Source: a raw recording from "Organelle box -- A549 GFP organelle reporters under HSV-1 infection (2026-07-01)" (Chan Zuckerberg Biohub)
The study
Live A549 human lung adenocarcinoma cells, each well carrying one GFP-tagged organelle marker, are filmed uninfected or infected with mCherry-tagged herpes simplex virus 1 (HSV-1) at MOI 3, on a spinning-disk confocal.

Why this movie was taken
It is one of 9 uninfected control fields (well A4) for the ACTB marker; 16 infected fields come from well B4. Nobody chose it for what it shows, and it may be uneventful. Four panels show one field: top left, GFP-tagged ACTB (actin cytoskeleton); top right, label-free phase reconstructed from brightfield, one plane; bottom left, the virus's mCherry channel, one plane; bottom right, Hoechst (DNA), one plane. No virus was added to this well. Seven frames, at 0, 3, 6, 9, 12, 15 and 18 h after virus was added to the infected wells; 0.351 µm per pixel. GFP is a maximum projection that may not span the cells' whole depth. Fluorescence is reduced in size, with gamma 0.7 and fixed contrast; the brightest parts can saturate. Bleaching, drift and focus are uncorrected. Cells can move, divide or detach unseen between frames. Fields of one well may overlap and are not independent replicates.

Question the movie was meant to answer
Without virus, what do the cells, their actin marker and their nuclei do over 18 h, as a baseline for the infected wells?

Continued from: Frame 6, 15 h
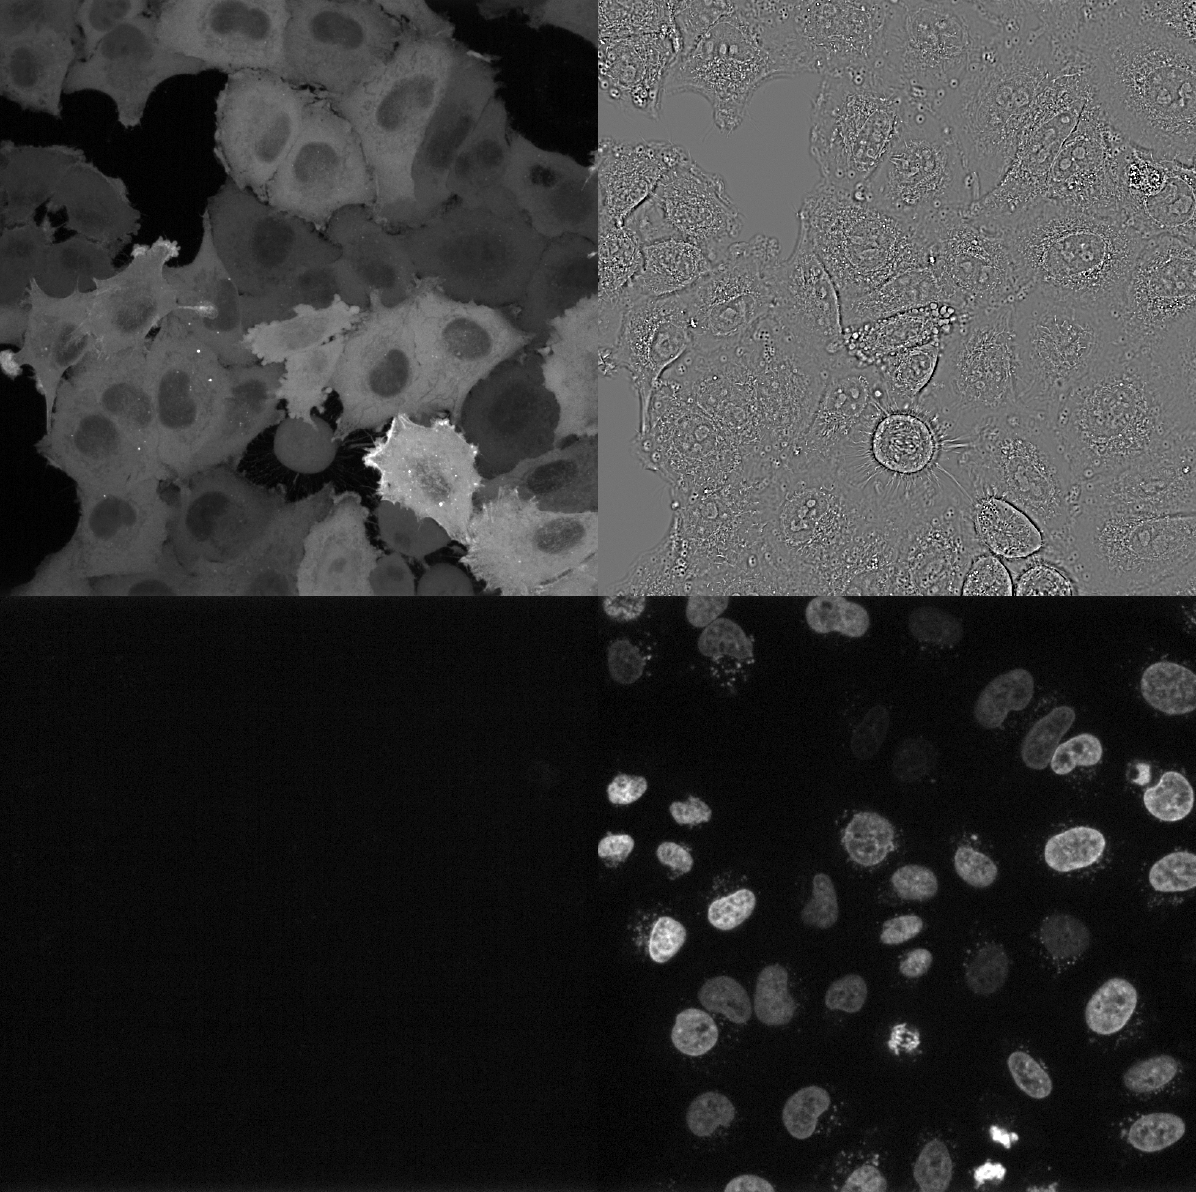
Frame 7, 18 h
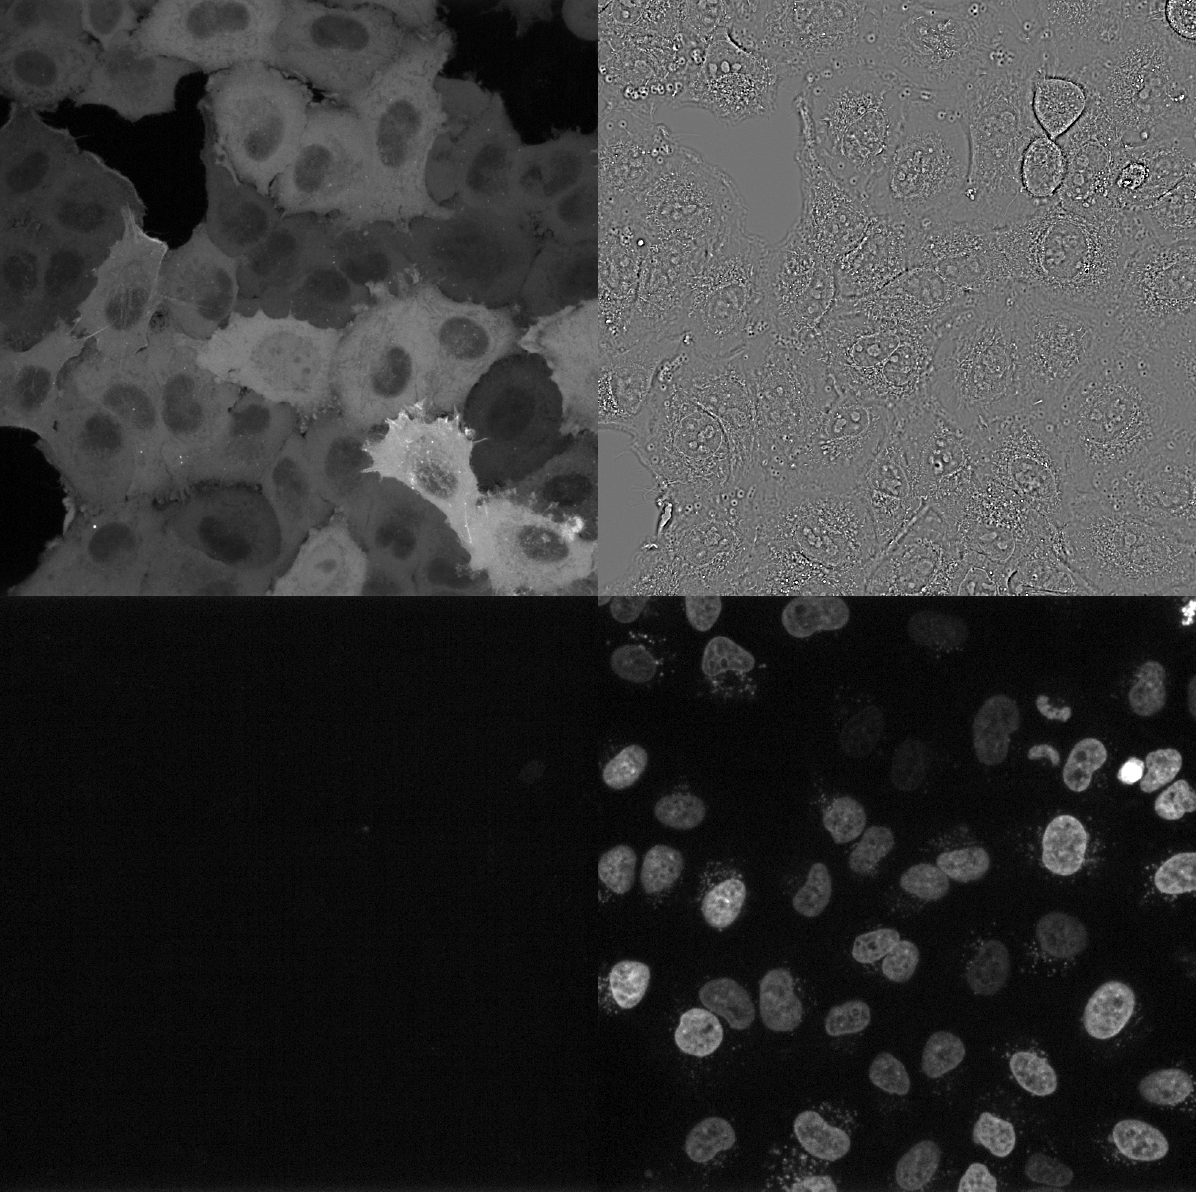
The cells at 15 h have exited mitosis, and others have entered it. The prometaphase cell has become two flattened daughters with oval nuclei, and the telophase pair near the lower edge has respread with decondensed chromatin, confirming both calls. The left-hand daughters' nuclei have grown from about 90 to 140–170 µm² and smoothed, and the cells have closed the gaps between them and advanced a broad lamella into open substrate, probably by branched-actin assembly.

In the upper right, two teardrop-shaped daughters joined by a narrow neck hold crescents of compact chromatin, fitting late cytokinesis. A corner cell has rounded with condensed chromosomes. A textured central nucleus and a kidney-shaped one on the right have probably each divided unseen. So has the cell lacking GFP: its nucleus, about 300 µm² at 15 h, is now about 170 µm² with half the Hoechst signal, and a second nucleus lies at the field edge. Division therefore does not depend on expressing the marker.

The small spiky daughters in the centre now share a GFP-ACTB-bright sheet with touching nuclei and no clear border: overlap, or possibly failed cytokinesis.

The dense Hoechst body persists beside the divided kidney nucleus, now round and saturated, with a faint mCherry-channel glow that is probably autofluorescence. Its long stay against one nucleus fits a corpse held in or under a neighbour better than a new death. The small mCherry speck lies beside one daughter of the gap-filling cell, probably a granule inherited at division.

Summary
These A549 cells keep cycling and moving, using one actin system for both. Polymerisation pushes out spikes and lamellae, while myosin-driven cortical tension rounds cells for mitosis. At 0 h they form loose islands of spread interphase cells, many with lobed nuclei. One cell carries almost no GFP and is visible only in phase and Hoechst. Three divisions are inferred by 3 h and one more by 6 h, while cells migrate into the gaps.

At 9 h a blebbing pair looks like either late division or apoptosis; by 12 h its respread daughters show it was division. Two more divisions follow by 12 h. At 15 h mitosis is caught directly, with a rounded prometaphase cell on retraction fibres, a telophase pair and several new nuclear pairs. By 18 h both have respread as daughters, the unlabelled cell has probably divided, another pair is in late cytokinesis and a corner cell has condensed chromosomes.

Visible nuclei rise from about 35 to 50, though some cells cross the field edge. The islands merge into a nearly continuous sheet: bare substrate falls from roughly a fifth of the field to a few percent. One dense, probably dead body is in focus from 9 h onward.

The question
The movie answers it clearly in kind but only partly in numbers. Without virus, the cells stay adherent, migrate, divide and fill most of the open substrate. GFP-ACTB remains cytoplasmic and edge-enriched, reorganising with spreading and mitosis without a field-wide collapse. Areas dark in GFP are not all bare, so coverage needs phase as well. Most nuclei stay intact, and shape changes are common. The mCherry channel stays essentially empty apart from one granule carried by a cell throughout, a streak at 9 h, and a faint glow at the dense Hoechst body from 9 to 18 h.

The 9 and 12 h frames show that blebbing can be survivable; 15 and 18 h best show mitotic rounding and recovery. So rounding, blebbing, compact chromatin or lobed nuclei alone cannot indicate infection. Three-hour spacing hides most divisions, and one field cannot give reliable rates.

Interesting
1. Nuclear shape looks reversible. By eye, lobed nuclei are common at 0 h and fewer by 18 h, and the folded nucleus yielded smoother daughters. Recovery from plating stress or envelope rebuilding at mitosis could explain this. Confidence is low to moderate: dim nuclei and one optical plane make outlines unreliable, and another field of this well (A4_4) still has lobed nuclei at 18 h. Test with lamin imaging in 3D and lineage tracking from plating.

2. That folded-nucleus cell may have become binucleate. Its separate-looking daughters at 15 h share a sheet with touching nuclei at 18 h, suggesting cytokinesis regression or simply overlap. Confidence is low. Test with a membrane marker and imaging every few minutes.

3. The dense Hoechst body is probably an older corpse, perhaps engulfed. A granular body with blurred Hoechst is present at 3 and 6 h; from 9 h a bright fragment sits against an indented nucleus, at 15 h in a hole in the neighbour's GFP-ACTB. Epithelial cells, airway cells included, can engulf dead cells (PMC5712531). Its mCherry-channel glow is probably autofluorescence, because mitotic chromatin of similar Hoechst brightness does not glow. Confidence is moderate for a corpse and low for engulfment. Test with 3D membrane imaging, LAMP1 and caspase-3 reporters, plus unstained controls.

